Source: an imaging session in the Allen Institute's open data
# VIP interneurons favour one direction of optic flow, and the mouse steps to another

When a screenful of dots drifted from back to front, this mouse stepped forward on its wheel, nearly every time and within a fifth of a second. The VIP interneurons of its visual cortex are a cell type known for firing during locomotion, so one might expect that to be their best stimulus. It was not. They responded most to dots sliding backward and downward, roughly as the ground ahead does when an animal walks, and those dots usually left the mouse standing still. In some visual areas, VIP activity even dipped when the mouse stepped.

A second surprise lay in primary visual cortex. A small disc of moving dots did almost nothing by itself. Placed inside a larger moving field, the same disc could decide whether the VIP population responded strongly or hardly at all.

## The cells and the experiment

VIP cells are inhibitory neurons named for the vasoactive intestinal peptide they make. Other work has established that they mainly inhibit somatostatin (SST) interneurons, which in turn inhibit the dendrites of pyramidal cells. Active VIP cells can therefore release the local excitatory network from inhibition. SST cells inhibit VIP cells in return, so a modest input to either side can tip the balance. Only the VIP side was observed here, and every statement below about SST cells is an inference.

One adult female mouse, expressing the calcium indicator GCaMP6f in VIP cells, was imaged for 69 minutes while head-fixed on a wheel. Four areas were recorded together, each at two depths between about 150 and 290 µm. There were 128 distinct, active cells: 36 in primary visual cortex (V1), 23 in the lateromedial area (LM), 49 in the posteromedial area (PM) and 20 in the rostrolateral area (RL).

The mouse first saw small grating patches, then full-screen gratings, then two minutes each of grey and black screen. Then came 2,024 trials of bright dots on black, each lasting one second with half a second between. The dots filled the whole screen, or a central disc about six dot-widths across, or both, with disc and surrounding field moving in different directions. The share of dots moving together, called coherence, was 100%, 60% or occasionally zero.

"Backward" below means front-to-back across the eye, and "forward" the reverse; these names assume the usual geometry, with the screen facing one eye. Responses are percentage changes in fluorescence from just before the stimulus. Differences between responses are in percentage points, and error ranges are standard errors across trials.

## The cells share a preferred direction

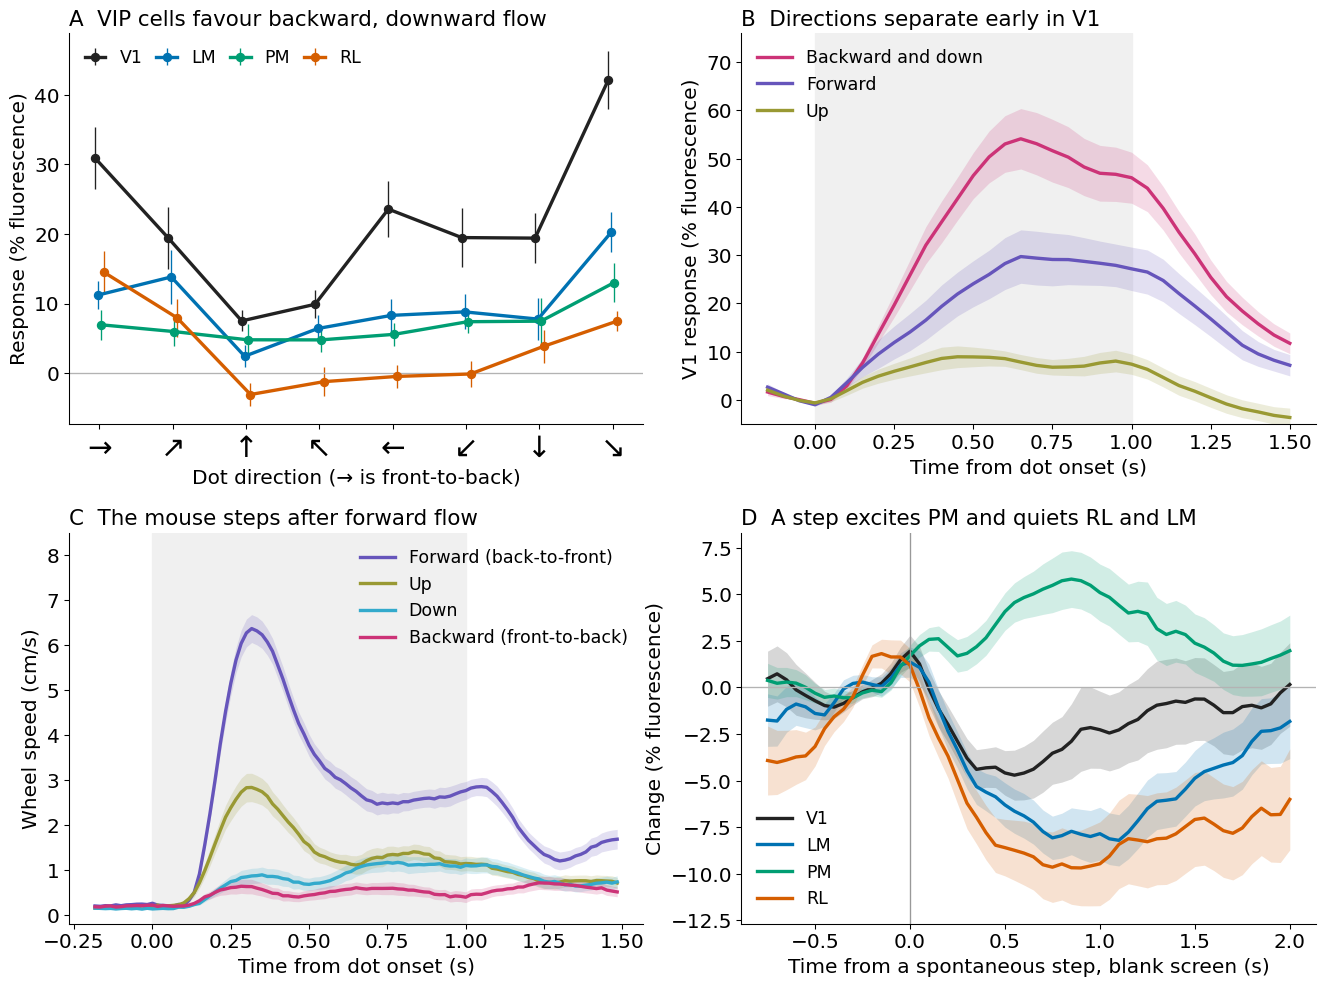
A wide field of dots drove 100 of the 128 cells more than the disc alone did, and only eight less. With fully coherent motion, 55 cells distinguished among the eight directions, and their preferences were lopsided. Thirty-six preferred backward-and-down motion and seven straight backward. None preferred upward or forward-and-up motion.

V1 showed this most strongly (panel A). Its cells rose by 42% for backward-and-down flow, 31% for backward, 24% for forward and less than 8% for upward. LM peaked at the same direction, at 20%, and RL at straight backward, at about 15%. PM leaned the same way, but its population preference was not distinguishable from chance. The V1 and LM peaks were as large in later trials as in earlier ones, and allowing for wheel speed and pupil size did not reduce the bias. In V1 the oblique peak belonged to the upper cells, which rose by 49%; the seven deeper cells rose by only 13%.

Direction mattered almost from the start. V1 responses to the best and worst directions parted by about 0.15 s (panel B). Across all areas, strongly driven cells reached half their peak at a median of 0.28 s. Each had its own reproducible speed, mostly between 0.18 and 0.47 s, but the areas followed no reliable order.

The bias required clean motion. At 60% coherence only 18 cells were tuned, mostly to other directions, and the V1 response to backward-and-down flow fell to 16%, close to the 14% evoked by wholly incoherent dots. Noise did not simply weaken everything, however. In trials that included a disc, LM cells responded more than twice as strongly to a noisy downward field as to a coherent one, 12% against 5%.

Millman and colleagues (2020, eLife) found that V1 VIP cells prefer front-to-back gratings, but only at low contrast. Here a similar bias appears with bright dots and extends beyond V1. Part of it may be inherited from the eye, since a backward bias in V1 and RL depends on direction-selective retinal circuits (Rasmussen and colleagues, 2020, Nature Communications). One guess is that VIP cells lift inhibition most when the scene moves as it would during walking, although this V1 site viewed the middle of the screen, not the ground.

## Forward flow triggers a step, and a step divides the areas

The mouse seldom ran, sustaining more than 5 cm/s for only 3% of the session. It mostly took isolated steps, and the dots controlled their timing (panel C). From standstill, a coherent forward-moving field triggered a step on 82 of 85 trials, or 96%. The rate was 56% for upward motion, about the same as for wholly incoherent fields. It was 21% for downward and 17% for backward motion, the last close to the 14% seen with the disc alone. The wheel began to turn 0.17 s after the dots appeared and travelled about 3 cm. The reaction was still common in the last ten minutes.

This looks like a position-holding reflex. A world that slides forward suggests that the body is slipping backward, and a step would correct the slip. Whether cortex takes part is unknown. The reaction does show that the VIP cells' favourite stimulus was not simply the one that made the animal move.

Sustained running had its familiar effect: 121 of the 128 cells were more active during the few bouts early in the session. A single step acted differently (panel D). After 57 spontaneous steps in front of a blank screen, PM cells rose by 5%, while RL cells fell by 9% and LM cells by 7%; a 3% dip in V1 was within the noise. About half of RL's fall undid a rise just before the step. Nor did the dips always occur: over 150 steps taken during the small patches, PM again rose by 5%, but RL and LM did not fall.

The split between PM and RL did appear during the dots. For identical stimuli, a step added 1.9 ± 0.6 points to the PM response and removed 5.2 ± 0.9 points from the RL response. Fourteen of the 20 RL cells were reliably reduced and two enhanced. V1 and LM showed no consistent step effect during the dots. Movement of the brain is an unlikely explanation, because inactive cell-sized structures in RL dimmed by only about 1% with a step. Wheel movement accounted for about a quarter of RL's preference for backward over forward flow.

Movement therefore seems to reach VIP cells by at least two routes. One is a widespread excitation during running, probably tied to arousal. The other is brief and differs by area and setting. RL borders somatosensory cortex, so touch or motor signals that recruit local inhibition are a plausible, untested source of its dip.

## A small disc controls V1, but only inside a larger field

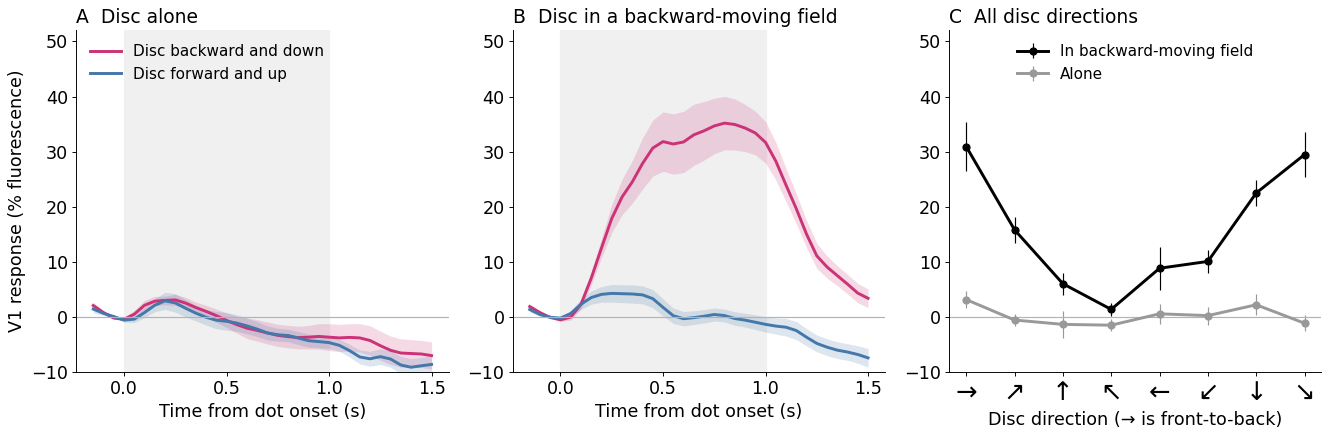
Alone, the disc evoked only a brief flicker of about 3% in the V1 population, and no cell reliably distinguished its direction. A disc moving backward-and-down and one moving the opposite way gave responses that differed by 0.4 ± 1.8 points (panel A).

Inside a backward-moving field, those same two discs gave responses of 30% and 1% (panel B). This was the most extreme pair, but it held in both halves of the session. The difference had the same sign in 34 of the 36 V1 cells and appeared within 0.2 s. It was not explained by stepping or pupil size. Turning the motion the wrong way in one small part of the screen abolished nearly the whole response.

The field mattered too: when it moved up, down or forward, the two discs differed by only 7 to 9 points. A forward field drove V1 by 15% to 24% whatever the disc did. Averaged over the four oblique discs it even beat the backward field, 19% to 14%. V1's liking for backward flow thus depends on what happens in the central patch.

Within a field, 26 V1 cells were sensitive to the disc's direction, against one of the 92 cells elsewhere. This probably reflects in part where each site looks in visual space. Most V1 cells with excitatory receptive fields had them on or beside the disc, whereas the PM site looked well below it. LM, however, also responded to patches at the screen's centre, yet was largely indifferent to the disc's direction. Some of the "surrounding" dots probably fell within the V1 cells' own receptive fields.

With gratings, VIP cells are known to respond more when centre and surround differ in orientation (Keller and colleagues, 2020, Neuron). These cells did not treat conflicting motion that way, and none reliably preferred it. Beyond the separate effects of the two directions, a conflict lowered the V1 response by about 5 points. That drop appeared only with fully coherent dots, and could be due to the disc's edge, which uniform motion lacked. The disc worked best when it moved in the population's favourite directions, whether or not it stood out (panel C, where the first black point is the uniform field).

A threshold could explain this. The disc alone may supply too little excitation to keep VIP cells firing. The field may bring them near the tipping point of their contest with SST cells, where a small directional input has a large effect. Because the field also brightens the screen, light level could contribute.

## Gratings suppress the cells, and dots lift them from a low baseline

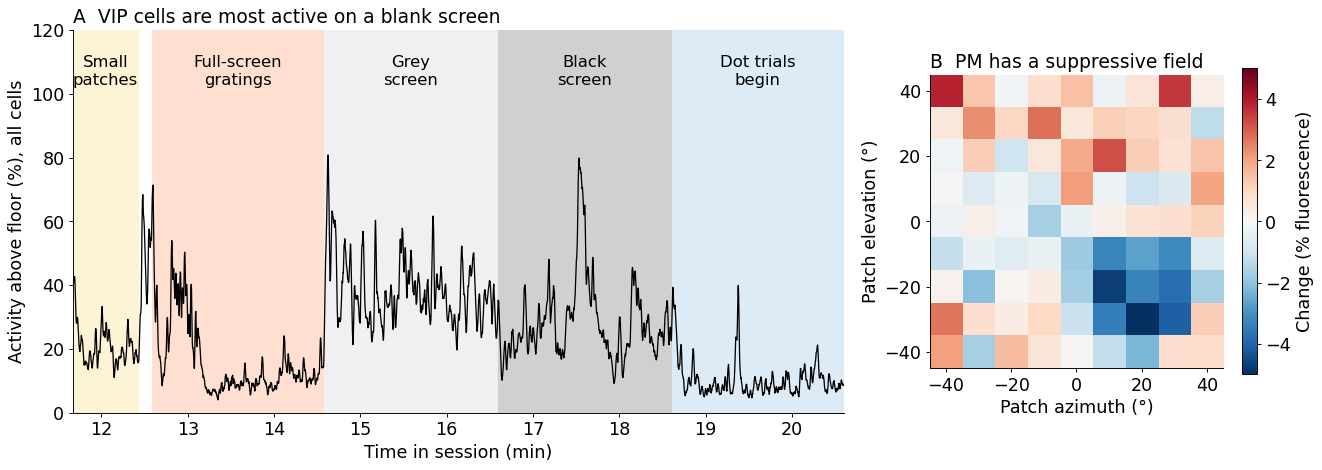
The cells were far from quiet on a blank screen. Measured above each cell's own floor, activity averaged 38% on grey and about 29% on black. It averaged only about 16% during the gratings and 16% across the dot trials, of which panel A shows the unusually quiet first minutes. In all, 114 cells were less active during gratings than on grey, and 110 were less active during the dot period. Individual gratings reliably suppressed 43 cells and excited almost none.

Low arousal does not explain the grating effect, since the pupil was about the same size as on grey and the mouse moved twice as fast. Each period occurred only once, so order may matter, but activity was still 36% in the second minute of grey.

The dots acted differently. They were shown on black, and V1 was about as active across the dot period as on the black screen, 18% against 19%. Only the other three areas fell, to roughly half. On this scale the average field lifted V1 to 24%, backward flow to its grey-screen level of 38%, and backward-and-down flow to 48%. When the field was withheld, V1 sank to 5%. The fields therefore excited the cells from a lowered baseline, which lingering inhibition or adaptation may have set.

Suppression by strong gratings is well known in VIP cells. More striking here is how local it could be. In PM, 19 of 49 cells had a reliable suppressive receptive field, and these were centred in the same region, 10° to 30° below the middle of the screen and to one side (panel B). Compared with the average patch, a quarter-second grating there lowered the PM population by 3.7% in trials not used to find the spot. The other three areas were unaffected by those patches, which rules out a general change of state. LM and RL had weaker suppressive zones of their own, and the V1 population had no consistent one. Twelve PM cells had excitatory fields, mostly at other positions.

The likely cause is inhibition driven by the local pyramidal cells that represent that part of space. The shared suppressive field would then be a negative image of the surrounding cortex's receptive field.

## Responses strengthen with repetition and with time

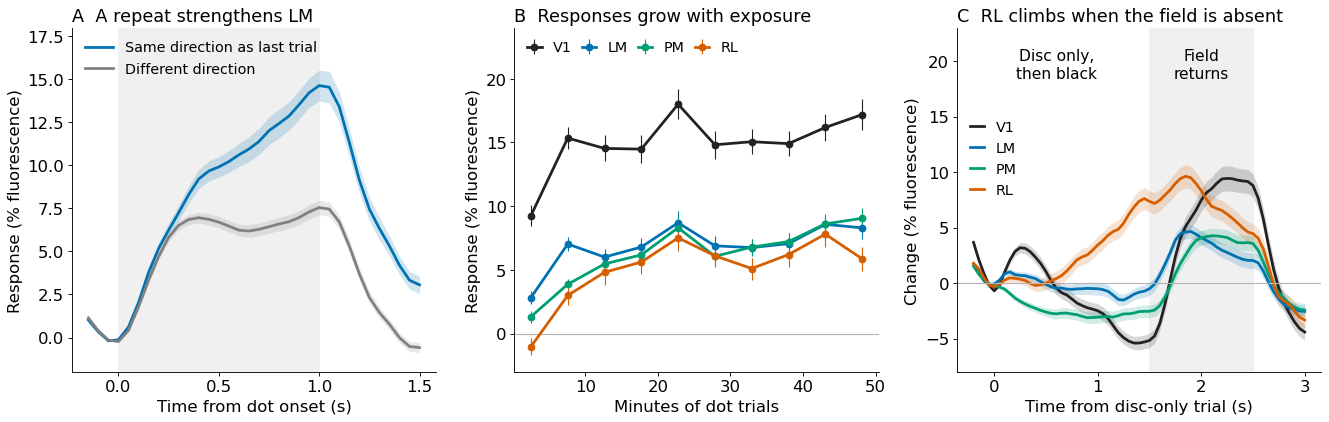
Sensory neurons usually respond less to a repeated stimulus. These cells responded more. When the field happened to move in the same direction twice in a row, the second response gained 4.1 points in LM, where the usual response was 7%. It gained 3.7 points in V1, 3.3 in PM and 1.4 in RL, after allowing for movement, pupil size and leftover activity. Sixty cells were reliably enhanced and none reduced.

In LM the gain held for all four main directions. It spared the initial rise and emerged about 0.3 s into the response (panel A). It was about half as large when one trial intervened, so the circuit's memory of direction lasts a few seconds. The simplest guess is that direction-selective inhibition normally cuts the response short, and that this inhibition adapts. Facilitating excitatory synapses could give a similar result.

Responses also grew slowly (panel B). From the first ten minutes of dots to the last ten, the average response to a wide field rose from 12% to 17% in V1 and from 5% to 8% in LM. It rose from 3% to 9% in PM and from 1% to 7% in RL. Seventy-nine cells grew reliably and three declined. V1 and LM made most of their gain within ten minutes, while PM and RL took about twenty. One event ran the other way: the very first dot field, after two minutes of darkness, evoked 53% in V1.

The slow growth does not look like rising arousal or drifting focus. Wheel speed ended about where it began, and inactive structures kept their brightness within 2%. The pupil narrowed by about 15%, though here it mostly followed the light. The eye did drift, which may contribute in V1. Activity between trials rose by less than two points, so it was mainly the response itself that grew. Weakening of the inhibition that the dots recruit is one candidate cause, and retinal adaptation to the flashing screen is another.

## RL cells climb when the field fails to appear

On disc-only trials, most of the screen stayed dark for two seconds instead of the usual half second. V1 and PM activity sank during this pause, but RL activity climbed (panel C). Ten of the 20 RL cells climbed strongly, all at the upper depth, compared with four of the 108 cells elsewhere. These ten gained about 17% by the time the next trial was due, reaching half that rise about a second after the field would have appeared. The disc's direction made no difference. Nor was the climb merely relief from stepping: with the mouse still throughout, it was 24% without the field and close to zero with it.

VIP cells in trained mice ramp up when an expected, familiar image is omitted (Garrett and colleagues, 2020, eLife), and it is tempting to read this climb as expectation. It was already full-sized in the first ten minutes, though that is time enough to learn a rhythm. It carried the cells to 29% above their floor, near the 33% they held on a steady black screen, as simple recovery from suppression would. Yet the field itself modestly excited these cells, and when two disc-only trials ran together they climbed on to 42%. A slow rebound from inhibition, a response to darkness and expectation all remain possible. No trial was entirely blank, so a slow response to the disc itself cannot be excluded either.

## What this suggests about the circuit

In this mouse, VIP cells were busy when there was nothing to see, and strong gratings held them down. Wide fields of dots excited them, most of all when a coherent field flowed backward and downward, and more so when the motion was repeated. If they act on SST cells here as they do elsewhere, cortex would be most disinhibited during running, in front of a blank scene, and during flow like that which walking produces.

That reading rests on one animal, one small site in each area, and calcium signals that report firing only indirectly. Differences between areas are entangled with differences in the part of the screen each site viewed. Even so, VIP cells imaged at the same moment moved in opposite directions after a step and during a pause, so a shared arousal signal cannot be all that they carry.

